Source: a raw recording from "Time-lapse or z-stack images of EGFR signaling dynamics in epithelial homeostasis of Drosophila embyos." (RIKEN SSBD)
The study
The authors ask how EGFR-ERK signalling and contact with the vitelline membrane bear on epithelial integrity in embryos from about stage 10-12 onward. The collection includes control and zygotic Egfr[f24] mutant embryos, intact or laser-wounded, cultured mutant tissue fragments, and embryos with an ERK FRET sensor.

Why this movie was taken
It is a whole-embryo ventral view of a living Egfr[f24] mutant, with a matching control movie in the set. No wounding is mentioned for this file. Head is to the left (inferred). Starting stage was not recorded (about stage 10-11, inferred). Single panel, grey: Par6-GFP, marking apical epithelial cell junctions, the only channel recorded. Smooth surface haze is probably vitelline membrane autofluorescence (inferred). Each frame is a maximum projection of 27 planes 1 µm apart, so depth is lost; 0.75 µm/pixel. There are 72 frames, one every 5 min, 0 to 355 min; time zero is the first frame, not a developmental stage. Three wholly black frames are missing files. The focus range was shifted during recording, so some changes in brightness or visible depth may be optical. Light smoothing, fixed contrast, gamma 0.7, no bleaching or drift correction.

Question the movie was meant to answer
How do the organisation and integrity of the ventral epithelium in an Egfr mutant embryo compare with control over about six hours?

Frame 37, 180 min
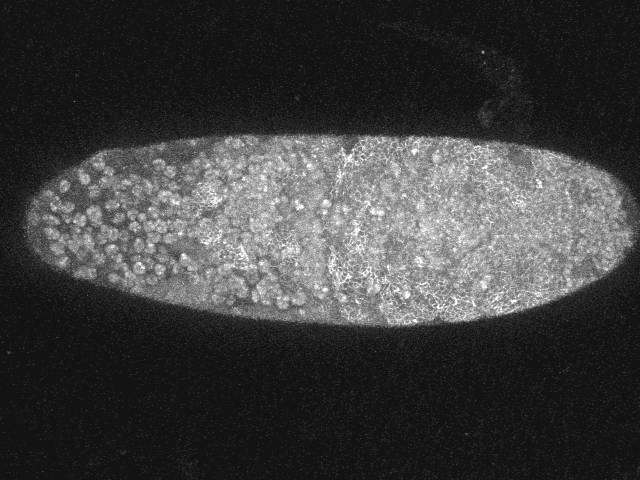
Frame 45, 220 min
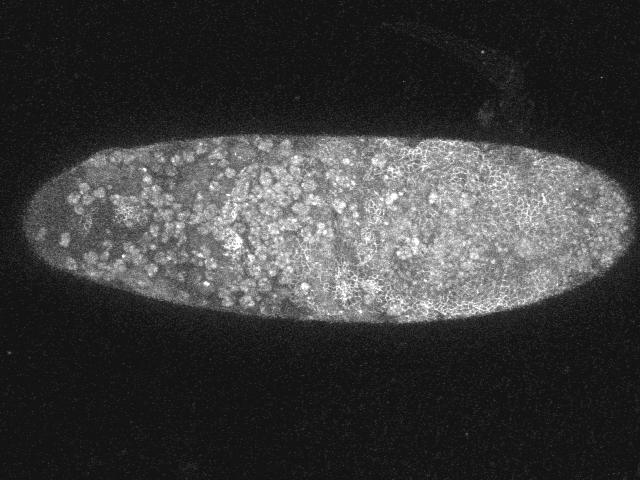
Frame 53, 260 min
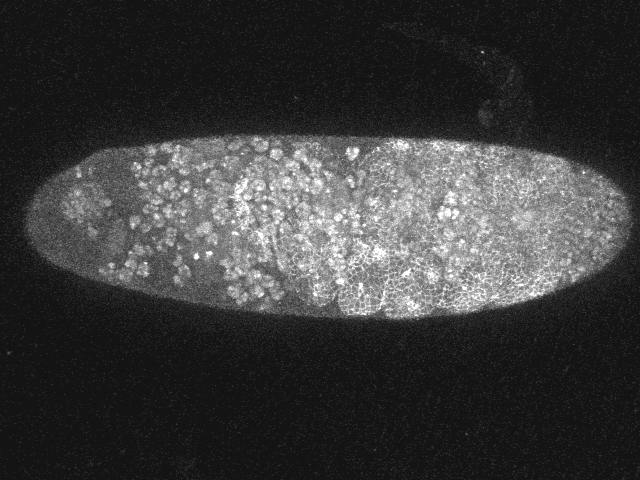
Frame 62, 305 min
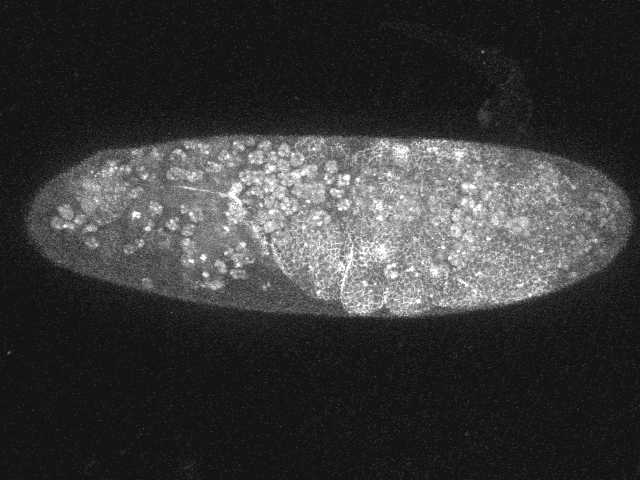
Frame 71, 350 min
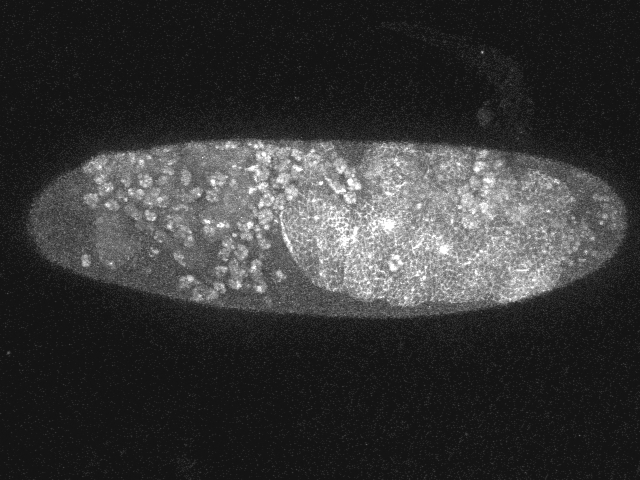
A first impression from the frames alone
The trunk goes from patchy, coarse outlines to a fine continuous sheet while the embryo as a whole disintegrates. Seen: at 40-100 min trunk outlines are patchy, and many cells in lateral patches look large and uneven. By 305-355 min outlines are finer, more even and nearly continuous, with a smooth Par6-lined front margin. Inference: survivors may reseal and repack without zygotic EGFR, so EGFR would be needed for survival or anchorage rather than for junction assembly itself. Uncovering by departing loose cells, rolling of lateral tissue into view and the focus shift are serious alternatives.

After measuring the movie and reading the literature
Late trunk sheet is mostly shifted flank tissue
In this one fly embryo lacking EGFR, the parts of the late tidy skin sheet that could be traced come mostly from the flank rather than the belly, and loose cells moved off its front part, so the film does not show that broken belly skin repaired itself.

The tests that would settle this finding cannot be run: there are no raw z planes, no labelled ventral cells and no second mutant movie. One further measurement goes partly against my reading: between 60 and 135 min, outline contrast rose in 19 of 23 tracked lateral points, but only 17 of 31 ventral points.

In this Egfr mutant the head and ventral skin fall apart into loose cells while part of the trunk stays epithelial. The two end states described by the first reader are present. Early outlines are clear only in lateral islands. Late, a lobed sheet with a bright front margin is plain. But the sheet occupies one flank, and the rest of the trunk remains hazy or covered.

Where tracking works, the sheet is flank tissue. Of 41 points on it at 315 min, 13 could be followed back to 210 min with a return check, and 12 of those 13 were on the lower flank. Nine reached 135 min, six in lateral tissue. Forward from 135 min, 6 of 6 trackable lateral points but only 2 of 18 ventral points reached the sheet zone. The trunk meanwhile moves about 30-37 um while external debris stays still. Loose cells then move off the front lobe, whose outline was already visible beneath them.

Limits are serious. Most sheet tracks failed, and the front lobe has no usable track (0 of 6). No checked track entered from beyond the embryo's edge, so I do not claim that hidden tissue rolled in. The early lateral rise in clarity may be focus, depth or real junction gain. The record says the focus range was shifted, and a maximum projection can make an intact layer look patchy. Smaller cells are not established: the apparent fall from about 40 to 30 um2 precedes 140 min and scrambled patches give similar values.

The control keeps a continuous sheet. The source paper reports early integrity, loss of junctional Par6 in about 70% of ventral epidermis, and retained thoracic ectoderm; it does not, in the text read, discuss the late sheet. Shen et al. filmed persisting, bunching epidermis beside a collapsing head in other Egfr alleles. Survival of some epidermis is therefore expected.

Verdict: the late sheet is real and, where traceable, mostly displaced flank tissue. Resealing of ventral epithelium is not supported; early junction gain in the flank is untested.

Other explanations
1. Focus, haze or depth change clarifying the lateral tissue (about 20% as main cause, likely contributor to the early change). For: focus range was shifted, only a maximum projection exists, and tissue moved 11-13 px between frames 13 and 28. Against: ventral points did not clear over the same interval (17 of 31), so a uniform focus change is not enough; measured displacement is later and large.
2. Real junction gain or resealing between islands (about 12%). For: 19 of 23 tracked lateral points gain contrast at 60-135 min; ventral strip contrast rises from 210 min; 2 of 18 ventral tracks reach the sheet zone. Against: no closing gap was seen, the late ventral rise coincides with loose bodies, and 16 of 18 ventral tracks stay outside the zone.
3. Cell division shrinking coarse stage-11 cells (about 3% as main cause). For: apparent area drops before 140 min. Against: not separable from texture; does not explain margin or lobes.

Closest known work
Nearest: PMC3620322, Shen et al. 2013 (opened). Live E-cadherin-GFP Egfr mutants lose head epidermal integrity while remaining epidermis bunches and bows, with failed or reversed germ band retraction. Same: surviving, moving epidermis beside collapse. Differs: other alleles, marker and dorsal focus; no ventral view of the sheet.
PMC10108703 (opened): same genotype and marker, very likely the same movie; reports the collapse and retained thoracic ectoderm, not the late sheet. Its cultured mutant fragments nearly completely collapse within 5 h, which argues against general resealing.
PMC6231689 (excerpts opened): EGFR represses hid, supporting a survival role; no sheet dynamics.
PMC5332939 (excerpts opened): background.
PMC3226689 (opening in search only, a check, not opened): EGFR/ERK in epithelial repair.
Searches on re-formed embryonic epithelium gave no match. Left as new: only the ventral view of surviving flank tissue shifting and being uncovered in one Egfr[f24] embryo.

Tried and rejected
Whole-strip watershed: merged blurred tissue. Finer watershed: indistinguishable from random-phase texture. Line/blob and ridge/valley indices: strong on control mesh at 60 min (z 10.2) but z -0.3 on the visible mutant sheet, and 1.48 on empty haze, so unusable. First shift measurement: clipped at 8 px per step, redone. Patch tracks without a full return check: of 9 landmarks in a check, 6 gave lateral positions and 3 (two of them in the anterior part) had minima below 0.2; replaced by a check. Earlier reading that tissue rolled in from beyond the limb: withdrawn, because 0 passing tracks reached the limb. One script failed.

